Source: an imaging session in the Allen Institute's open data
# A motor cortex neuron that fired hardest after it had been paid

One neuron in the motor cortex of a thirsty mouse was given control of a water spout. When the neuron fired during a trial, the spout moved towards the mouth. The neuron did fire, but mostly at the wrong time. Its largest and longest bouts came just after a drink, when firing could earn nothing. Worse, the next trial could not begin until the neuron fell quiet, so these bouts held up the task for about a fifth of the session.

The neuron was not alone. After a reward, the surrounding circuit typically stayed in a different state for ten seconds or more. A few cells switched on, a normally busy cell switched off, and the response to the start of the next trial was nearly three times as large. Over 22 minutes the mouse showed no sign of learning the task. What this session shows instead is the activity that learning would have had to work with, and how long one drink echoes through the upper layers of motor cortex.

## The circuit and the task

Layer 2/3 of primary motor cortex combines input from sensory cortex, frontal cortex and thalamus, and drives the deeper neurons that project to the brainstem and spinal cord. Its cells also report what has just happened. In mice reaching for food, separate groups signal success and failure (Levy et al., 2020, Neuron).

Here, 22 hand-picked cells were imaged 125 µm below the surface in an adult male mouse whose excitatory neurons made the slow calcium indicator GCaMP6s. Activity is given as ΔF/F, the percentage rise in a cell's brightness above its own baseline. All measurements below come from this one session.

Each trial began with the spout pulling back and a tone. Whenever one cell, the conditioned cell, was brighter than a threshold, the spout stepped forward, faster the brighter the cell. Nine steps, about 6 mm, within 10 seconds made a hit, and a lick then released water. Anything less was a miss. The mouse scored 35 hits in 73 completed trials and drank in bouts of about 2.5 seconds. In the published version of this task, mice typically raise the conditioned cell's activity within tens of trials (Daie et al., 2026, bioRxiv preprint).

This session had an extra ingredient. After every trial, a blue light came on for 1.4 to 5.8 seconds, set to one fifth of the previous trial's unlit time. On hits it began 2.25 seconds after the water, and on misses as soon as time ran out. The cells could not be seen during the light or for just over a second afterwards. The mouse had been injected with a virus, but the records do not say which, nor what the light was for. Before the task came about 3.5 minutes of rest and a short block of 13 apparent light pulses.

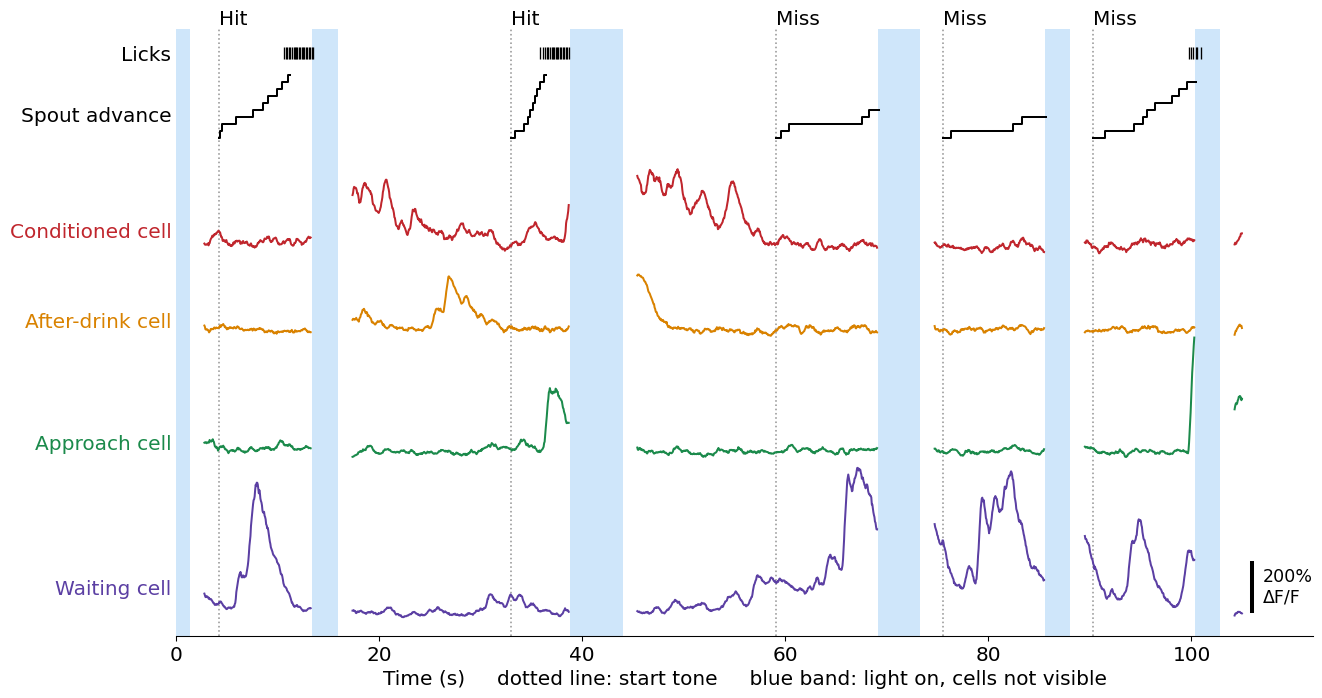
These five consecutive trials introduce the four most distinctive cells. The conditioned cell wins two hits with small signals, and after each it produces something far larger. The after-drink cell joins it. The approach cell can fire as the spout comes close. The waiting cell takes over during a run of misses.

## 1. The conditioned cell did most of its firing after the reward

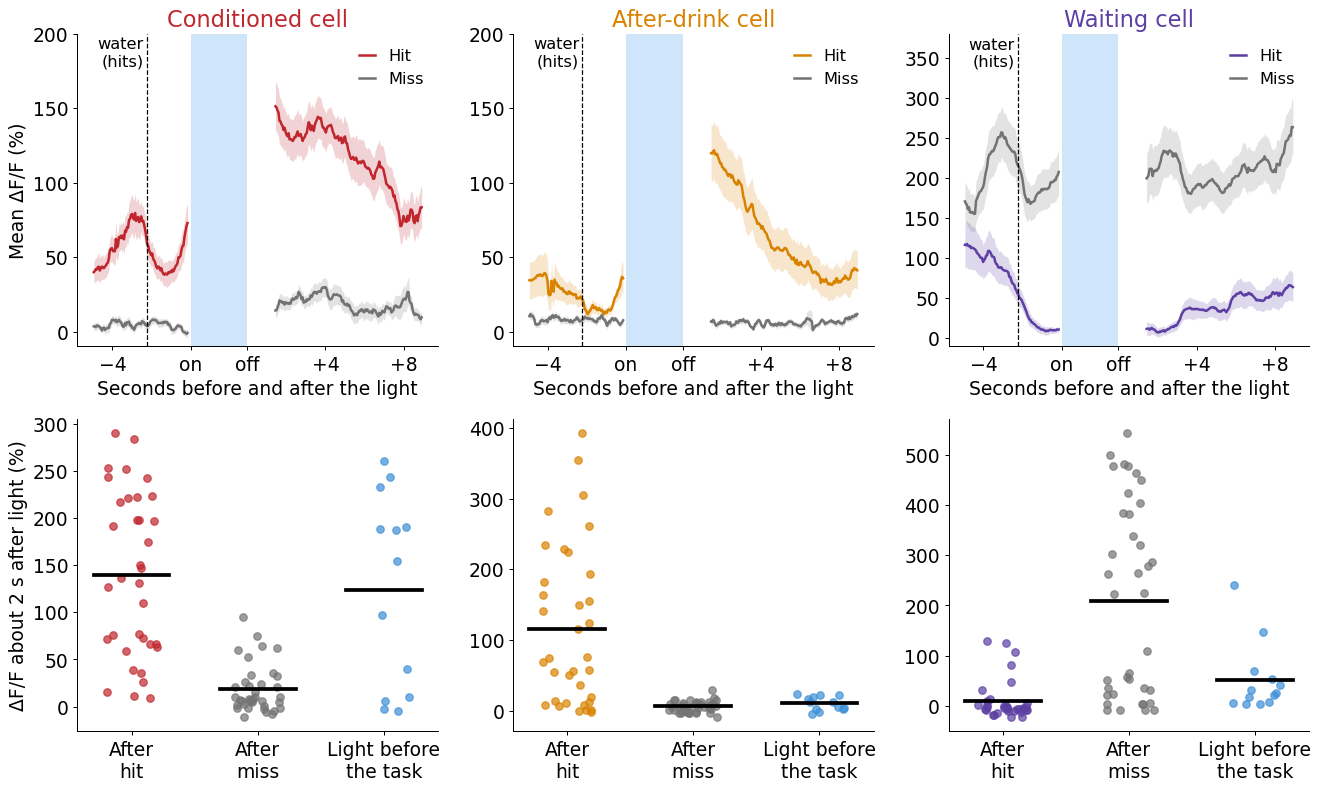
The upper panels show averages with standard errors, the lower panels single trials. In the last second before the spout arrived, the conditioned cell averaged 77% ΔF/F. It dipped to about 40% while the mouse drank, then began to climb again about 1.5 seconds after the water. When it came back into view after the light, some 7 seconds after the water, it stood at 140%. At the same point after a miss it stood at 18%. On 27 of 35 hits, this later activity exceeded the activity that had earned the reward.

The cell then stayed active in repeated bursts, too long and too uneven to be the fading glow of the indicator. It delayed the next trial by a median of 7.5 seconds after a hit, and once by 20 seconds. After most misses there was no delay. The delays added up to 287 seconds, or 22% of the session.

Of all the cell's visible signal above threshold, 79% fell in the pauses after hits and only 12% in the periods when it could move the spout. The rule itself inflates that share, since a pause lasted as long as the cell stayed active. But a fixed window tells the same story. Two seconds of after-reward activity would have brought the spout all the way in on 21 of 35 occasions. Only 8 real trials were won that fast.

Was the light responsible? It may have contributed. In the block before the task, where behaviour was not logged, the cell was strongly active after 8 of the 13 pulses and averaged 124%, about as much as after a hit. But light alone cannot explain the gap between hits and misses. With pulses of about 2.5 seconds, the cell reached 108% after hits and 23% after misses. And the second rise could precede the light: the average went from 39% to 67% (p = 0.008), with a clear rise on about a third of hits.

My guess is that the cell follows a movement or an aroused state, such as a shift of the forelimbs, which a drink usually provokes and an unfamiliar flash often does. Daie and colleagues also saw after-reward activity lengthen the pauses, by about a second as mice learned, and describe it as lingering from the trial. Here it was a separate, second bout, present from the very first reward.

## 2. Another cell fired only in the wake of a reward

The after-drink cell was much more selective. It was silent at rest and through the early block of light pulses. In the task it was active, meaning above 50% ΔF/F shortly after the light, following 23 of 35 hits and none of 38 misses. It averaged 116% after hits and 6% after misses. It spent about 90 seconds above 100%, and throughout that time the most recent outcome was a hit.

A few licks were not enough. On four misses the mouse licked the spout without getting water, one to six times against about 20 on a hit, and neither this cell nor the conditioned cell responded afterwards. The after-drink cell was also near its lowest during the first second of drinking. It came on late, sometimes just before the light and more often while hidden by it.

The two cells shared an occasion more than a signal. From one hit to the next, the size of one cell's response said little about the other's (rank correlation 0.21, not significant). Two more cells showed weaker versions of the same preference for hits.

After-reward activity waned with repetition. The 21 cells other than the conditioned cell averaged 34% following the first eight rewards and 20% following the rest, with no clear decline after misses. The downward trend was significant for the group (p = 0.007), but not for the after-drink cell alone or for the conditioned cell. Pyramidal cells in motor cortex are known to habituate to reward over days (Lee et al., 2022, eLife). The drive here may be something that follows drinking, such as swallowing, wiping the face or resettling, which could become less vigorous as the session goes on. Since the light followed every drink, a response that needs both cannot be excluded.

## 3. The busiest cell shut down around the drink and recovered slowly

The waiting cell did the opposite. It was very active at rest, averaging 133%, and more so during the last seven seconds of misses, at 191%. On hits it began to fade before the water came, and during drinking it fell to 11%. After the light it was still at 11%, against 209% after a miss. It exceeded 200% after 20 of the 38 misses and after no hit. Ten to twelve seconds after the light, often during the next trial, it had recovered only to 84%.

Water was not needed to silence it. After the four misses with dry licks it averaged just 8%, so going for the spout may be enough.

A second busy cell also fell silent during drinking, from 63% to 1%. But it was fully back within two seconds of the light ending. So the long suppression belonged to particular cells and was not a general dimming of the tissue.

It would be tempting to call the waiting cell a failure detector, but its activity at rest, when there was nothing to fail at, argues against that. It also tracked the depth of the brain under the microscope (correlation 0.56), which differed by about 1.4 µm between its active and silent periods. Such a shift is unlikely to triple a cell's brightness, and an inactive cell changed by only 4 percentage points. More probably the cell and the brain's position both follow posture, with the cell firing when the mouse is settled and idle.

The waiting cell and the conditioned cell were opposed during the task (correlation −0.28) but not at rest (+0.17). That favours opposite drive from the events of the task over fixed mutual inhibition between the two.

## 4. The other cells reflected the last outcome but did not foretell the next

Shortly after the light, 13 of the 22 cells differed between hits and misses. Four were higher after hits and nine after misses, although background glow could explain four of those nine. No licks were detected in this window.

Even without the conditioned cell, the other 21 identified the outcome just past on 90% of held-out trials. With outcomes shifted against the activity, accuracy seldom exceeded 60%. Just before the next tone, which came a median of 14 seconds after the water on rewarded trials, they still identified it on 81%. That second figure may partly reflect the longer pause after hits.

The same activity predicted the coming trial's outcome on only 47% of trials, which is chance. So the difference seems to have been built afresh with each trial. The conditioned cell itself was more telling, standing at 36% before hits and 10% before misses, probably just a head start towards its threshold.

The pattern resembles the outcome signals found in reaching mice, but it need not be a memory held in cortex. The brain's depth differed by about 1 µm between hits and misses, and alone identified the outcome on about 70% of trials. The cells still scored 89% among trials of similar depth, but a body that stays in a different posture after drinking could produce both results.

## 5. The response to a trial's start was nearly three times as large after a reward

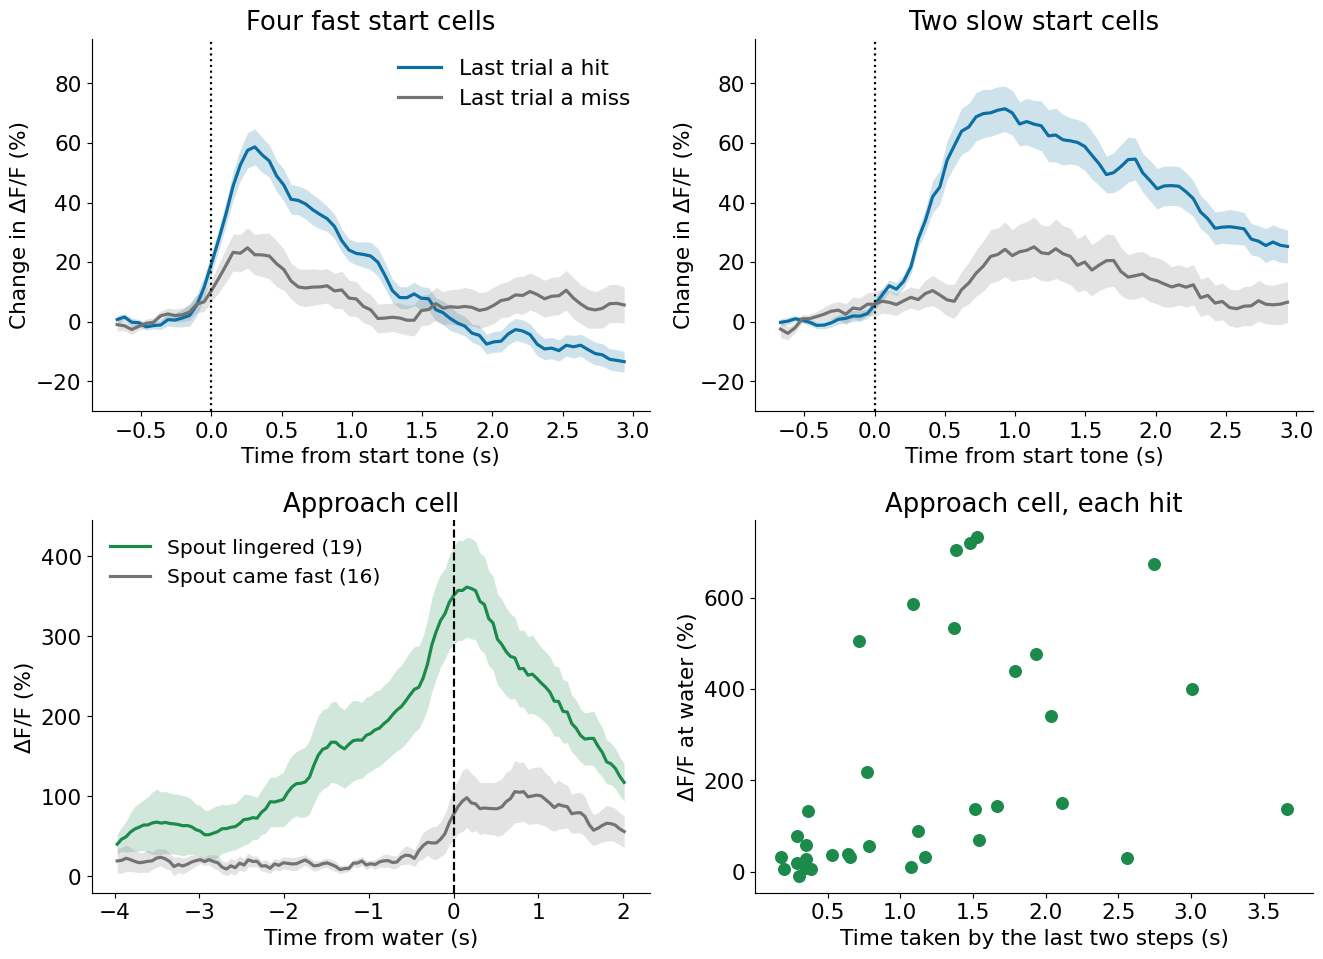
Ten of the 22 cells rose by about 14% or more when a trial began, against 5% in the inactive cell, a rough measure of background. The clearest responses came in two waves, shown in the upper panels. Four fast cells reached half their peak within about 0.1 seconds of the tone. They seemed to be rising already as it sounded, so they may have responded to the spout pulling back 0.18 seconds earlier. Two slow cells reached half their peak at 0.4 to 0.5 seconds. A sensory volley followed by the animal's own reaction would give this sequence.

Both waves depended on the previous trial. These six cells and one other start cell rose by 41% on average after a hit and by 14% after a miss (p < 0.0001), although three of them differed mainly by starting lower. The longer pause after hits does not seem to explain this. Among trials that followed short pauses, fewer than ten of them after hits, the figures were 37% and 16%. The start response did not fade over the session.

The spout had farther to retreat after a hit, which is a real rival. However, responses after misses did not grow with the distance it retreated, and were only 18% when it had come within two steps of the goal. Heightened arousal after a reward is a plausible cause, though a spout withdrawing from right at the mouth may be a special stimulus.

The conditioned cell shared the effect, rising by 41% after hits and 5% after misses. Some of this may be its after-reward bout resuming after the brief lull that allowed the trial to start. Either way, it paid. Wins in under 3 seconds followed 10 of 35 hits but just 1 of 37 misses (p = 0.003). The overall chance of a hit was 60% after a hit and 35% after a miss, a less certain difference (p = 0.06).

## 6. One cell fired when the water was almost within reach

The approach cell, in the lower panels, was silent at rest, yet in the task it produced the largest signals of any cell, up to about 800%. It averaged 15 to 25% while the spout was in the middle of its travel, 89% with two steps to go and 207% with one to go, though only about 50% on the median trial. It peaked about 0.15 seconds after the water and then declined while the mouse was still licking.

It responded most when the spout lingered. When the last two steps took more than a second, it reached 337%. When they took less, it reached 78%. The relation held across single hits (rank correlation 0.61). The drinks were similar, but a lingering spout drew about three licks before the water, against one. Water was unnecessary: after all four misses with dry licks, the cell stood between 220% and 560%.

It was not a simple gauge of distance, however. It stayed quiet on several slow approaches, and 17 of its 32 large events had no detected lick within two seconds, some occurring with the spout far away. My guess is that it follows attempts to get at the spout, perhaps stretches of the tongue or forelimb that need not make contact. A lingering spout would invite more attempts and give the slow indicator time to add them up.

## 7. The cell showed no sign of learning, and the task quietly became harder

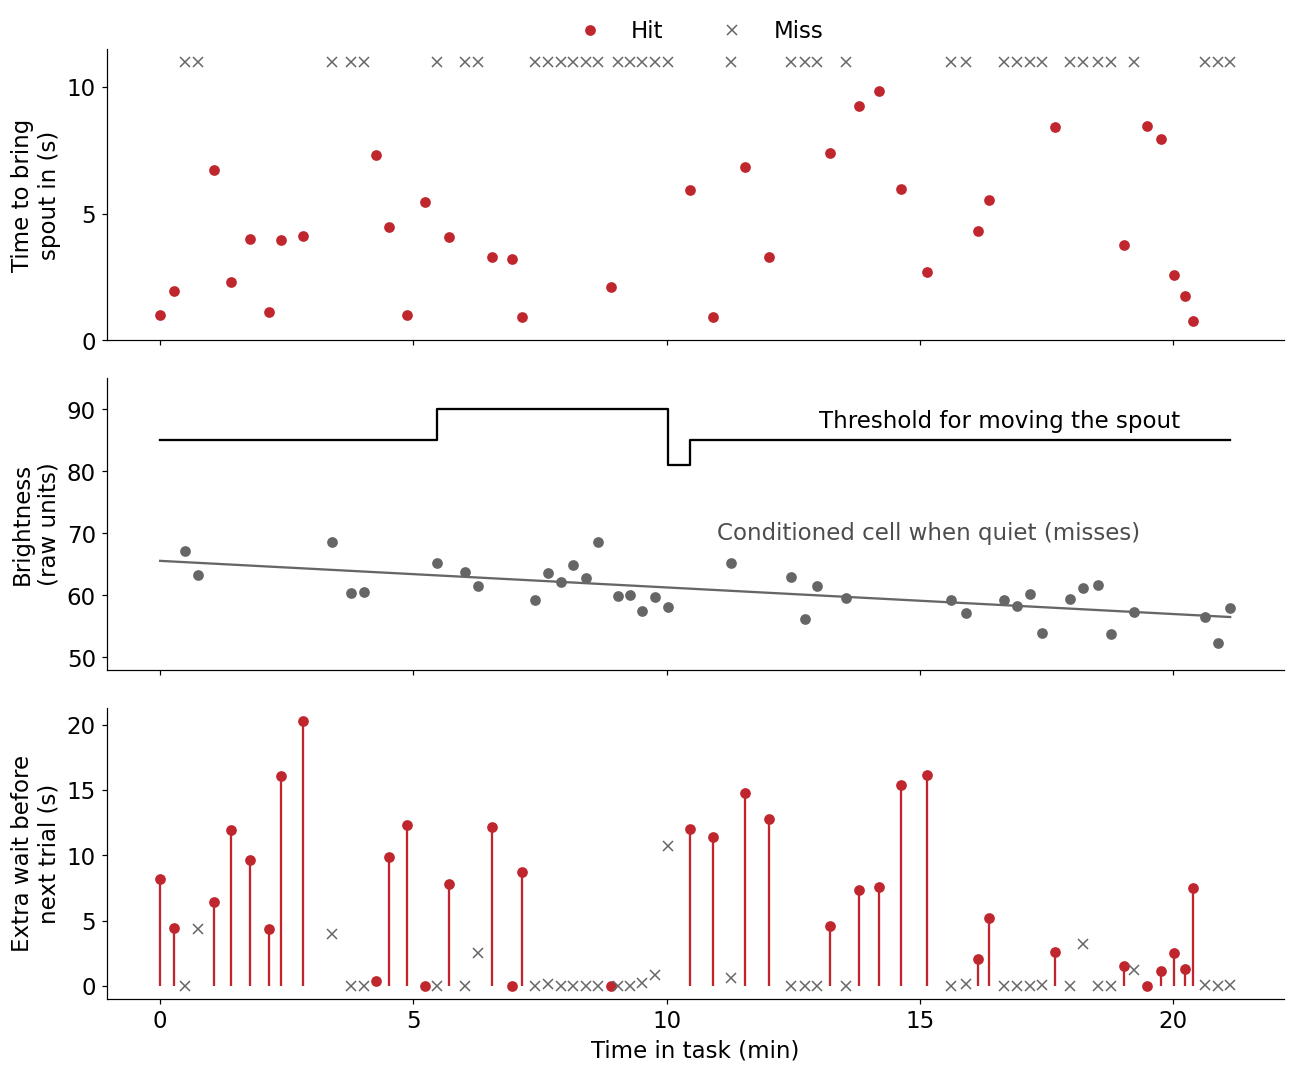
The mouse hit on 8 of the first 10 trials and on 27 of the remaining 63. The conditioned cell's activity during trials showed no trend (rank correlation with trial number −0.05), and neither did its activity in the second before success. Its resting activity, played through the same rule, would have won 48 to 72% of ten-second periods, depending on the brightness assumed. The mouse actually won 48%. That comparison somewhat favours rest, because real trials began only when the cell was quiet, but it gives no evidence of acquired control.

The poorer later performance need not mean that the circuit got worse. As the middle panel shows, the cell's quiet brightness sank by 14%, perhaps through bleaching or a slight shift of the tissue. The threshold did not follow it down, and for 18 trials it was raised. The gap to be crossed was small enough for measurement noise to matter: on misses the cell averaged only 7% ΔF/F, yet the spout still took a median of four steps. With the starting brightness and threshold restored, an estimated 19 of the 38 misses would have been hits, compared with 2 when the recorded signal is replayed unchanged.

The feedback was therefore probably a poor teacher. The spout often moved when the cell had done almost nothing, and it gave nothing for the cell's strongest bouts.

The light offers another possible reason. A similar schedule, with blue light on for a fifth of the time, has been used to switch on an inhibitor of CaMKII, an enzyme needed for synaptic strengthening (Widmer et al., 2022, eLife). This may have been an attempt to block plasticity, or a control for one. That is only a guess, and a single session with no light-free trials cannot show that the light prevented learning.

## What the session suggests

These layer 2/3 cells divided the pursuit of water among themselves. Some marked the start, one marked the near approach, a few marked the aftermath of drinking, and one filled the idle time. Several that were silent at rest became strongly active in the task. The conditioned cell already had a place in this sequence, and it came after the reward. To master the task, the circuit would have had to drive it reliably before the drink as well. In these 73 trials it did not.

